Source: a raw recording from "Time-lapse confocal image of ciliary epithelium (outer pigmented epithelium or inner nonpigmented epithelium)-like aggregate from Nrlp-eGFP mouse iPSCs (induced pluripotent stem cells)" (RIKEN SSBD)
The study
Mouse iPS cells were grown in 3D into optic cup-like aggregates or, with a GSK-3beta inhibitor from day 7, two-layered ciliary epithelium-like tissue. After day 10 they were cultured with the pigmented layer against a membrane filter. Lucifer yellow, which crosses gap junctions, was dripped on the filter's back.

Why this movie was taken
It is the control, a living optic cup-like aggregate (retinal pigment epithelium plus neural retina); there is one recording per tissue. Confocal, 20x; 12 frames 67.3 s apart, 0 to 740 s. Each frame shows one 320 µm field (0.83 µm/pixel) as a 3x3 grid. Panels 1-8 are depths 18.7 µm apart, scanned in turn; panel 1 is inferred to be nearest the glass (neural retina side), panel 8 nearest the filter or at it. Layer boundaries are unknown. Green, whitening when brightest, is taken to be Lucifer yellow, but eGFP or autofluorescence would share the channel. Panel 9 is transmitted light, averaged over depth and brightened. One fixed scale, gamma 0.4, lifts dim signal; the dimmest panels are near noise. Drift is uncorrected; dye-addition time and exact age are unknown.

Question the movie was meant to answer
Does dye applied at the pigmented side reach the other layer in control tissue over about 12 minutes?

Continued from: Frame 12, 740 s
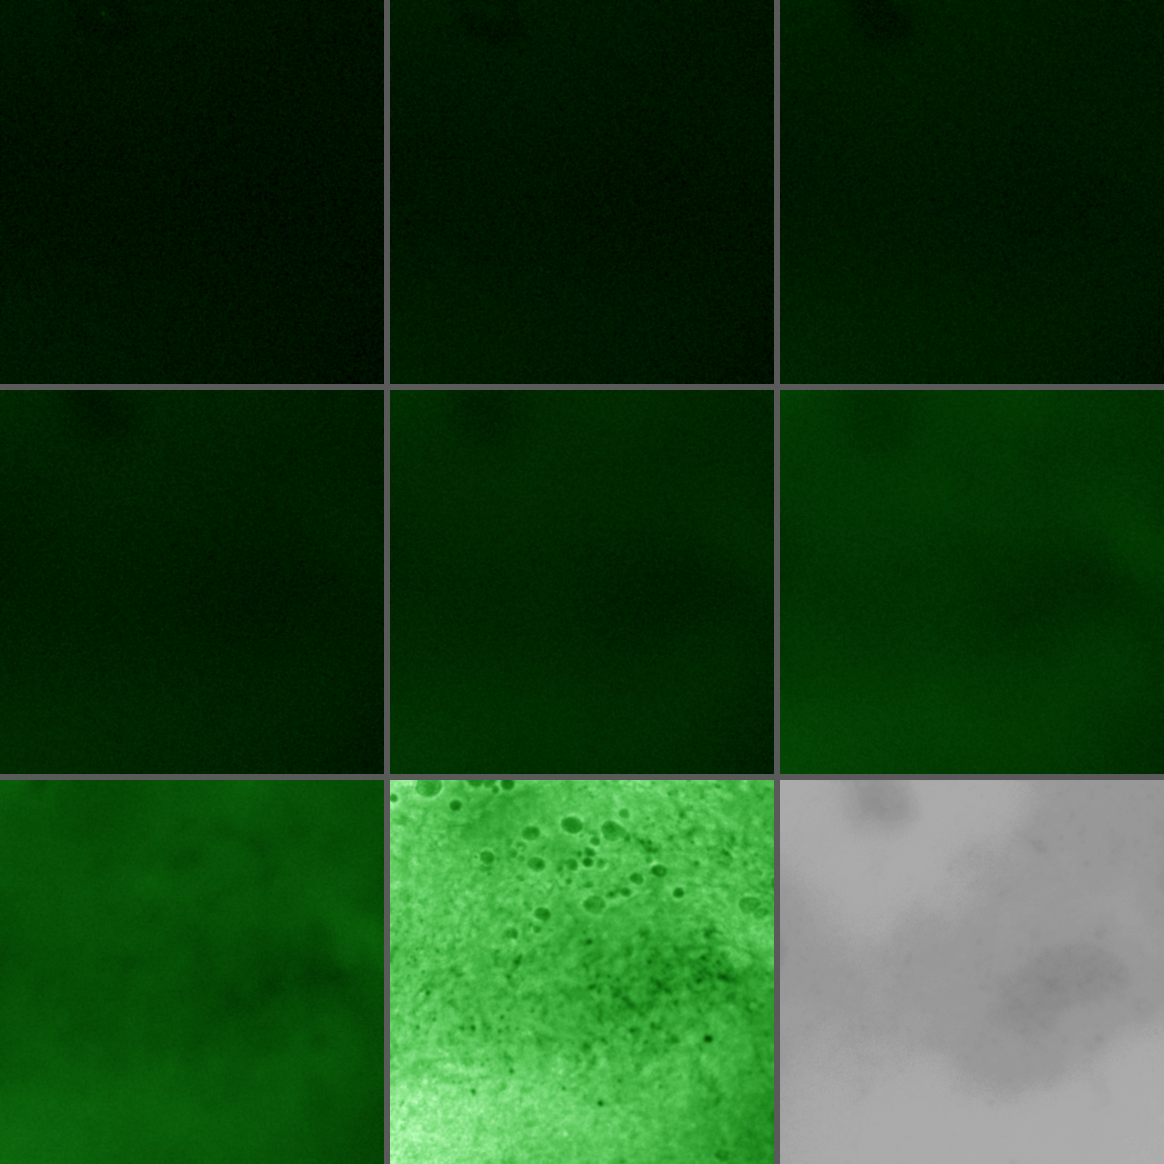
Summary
An optic cup places pigmented epithelium against neural retina. In the eye, tight junctions between mature pigment cells limit leakage, while gap junctions mainly couple cells within each layer. Ciliary epithelium instead couples its two layers for aqueous humour secretion. Lucifer yellow applied at the pigmented side therefore tests for a ciliary-type link.

Dye probably arrived during the first scan. At 0 s the filter-side plane was already intense, while the planes nearest the glass may have been scanned before dye. By 67 s a faint haze, graded toward the filter, had risen about two and a half to three and a half times in the five planes nearest the glass. It then levelled off and slowly lost up to about 8%, staying steep and outline-free through 740 s. Its pattern resembles a blurred copy of the filter-side plane, which fits stray light from the dye reservoir better than filling cells. The filter-side plane itself dimmed by about a quarter. Rounded bodies there stayed darker than their surroundings and in place, but beside one pair of them small patches brightened against this trend at 202 s, 404 s and 538–605 s. The control thus shows no detectable transfer, and general loading of pigmented cells was never seen.

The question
No dye transfer to the presumed retinal side is visible over about 12 minutes. The movie answers only partly. Comparing 67 s with 404 and 740 s shows a stable, slightly fading depth gradient and no emerging cell outlines; the change from 0 to 67 s is better explained by dye arriving during the scan. The companion ciliary epithelium-like recording does show cell-scale structure that brightens strongly on the glass side, so such cells can be seen in this assay, although focus drift and a much shallower stack prevent a direct comparison. Strong, fast coupling or an open extracellular route is therefore unlikely here if dye reached and loaded the pigmented cells. Neither step is demonstrated: the filter could have held dye back, and the layer boundary is unknown. Weak transfer, or some steady extracellular dye within the haze, remains possible.

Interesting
1. Cell-sized patches, roughly 60–110 µm², brighten in steps at the filter side, by about 11% in one interval at 404 s, and persist. Single cells may be losing their seal and admitting dye, or dye may be entering pockets under the filter. That they brighten is fairly clear; their identity is not. A membrane marker plus a large, junction-impermeant dextran would separate a leak from loading.

2. A small dense body near the glass has a compact bright core at 0 s, before the haze, and keeps it afterwards inside a dark rim. Its cells may have autofluorescence or some eGFP. The signal is reproducible but its source is unknown. Spectral imaging before dye, then Nrl and eGFP staining, would test this.

3. Rounded bodies, roughly 8–20 µm across, stay darker than the surrounding dye throughout. They could be intact cells or vesicles, but also bubbles or droplets. Membrane and nuclear dyes, plus gentle permeabilisation, would distinguish them.

4. The filter-side plane dims by about 26% from 67 to 740 s, while the haze falls by only about 4–8%. Dye there may be bleaching or diluting rather than entering tissue, and slight focus drift could contribute. Raw intensities at different scan rates, with a cell-free filter control, would test it.

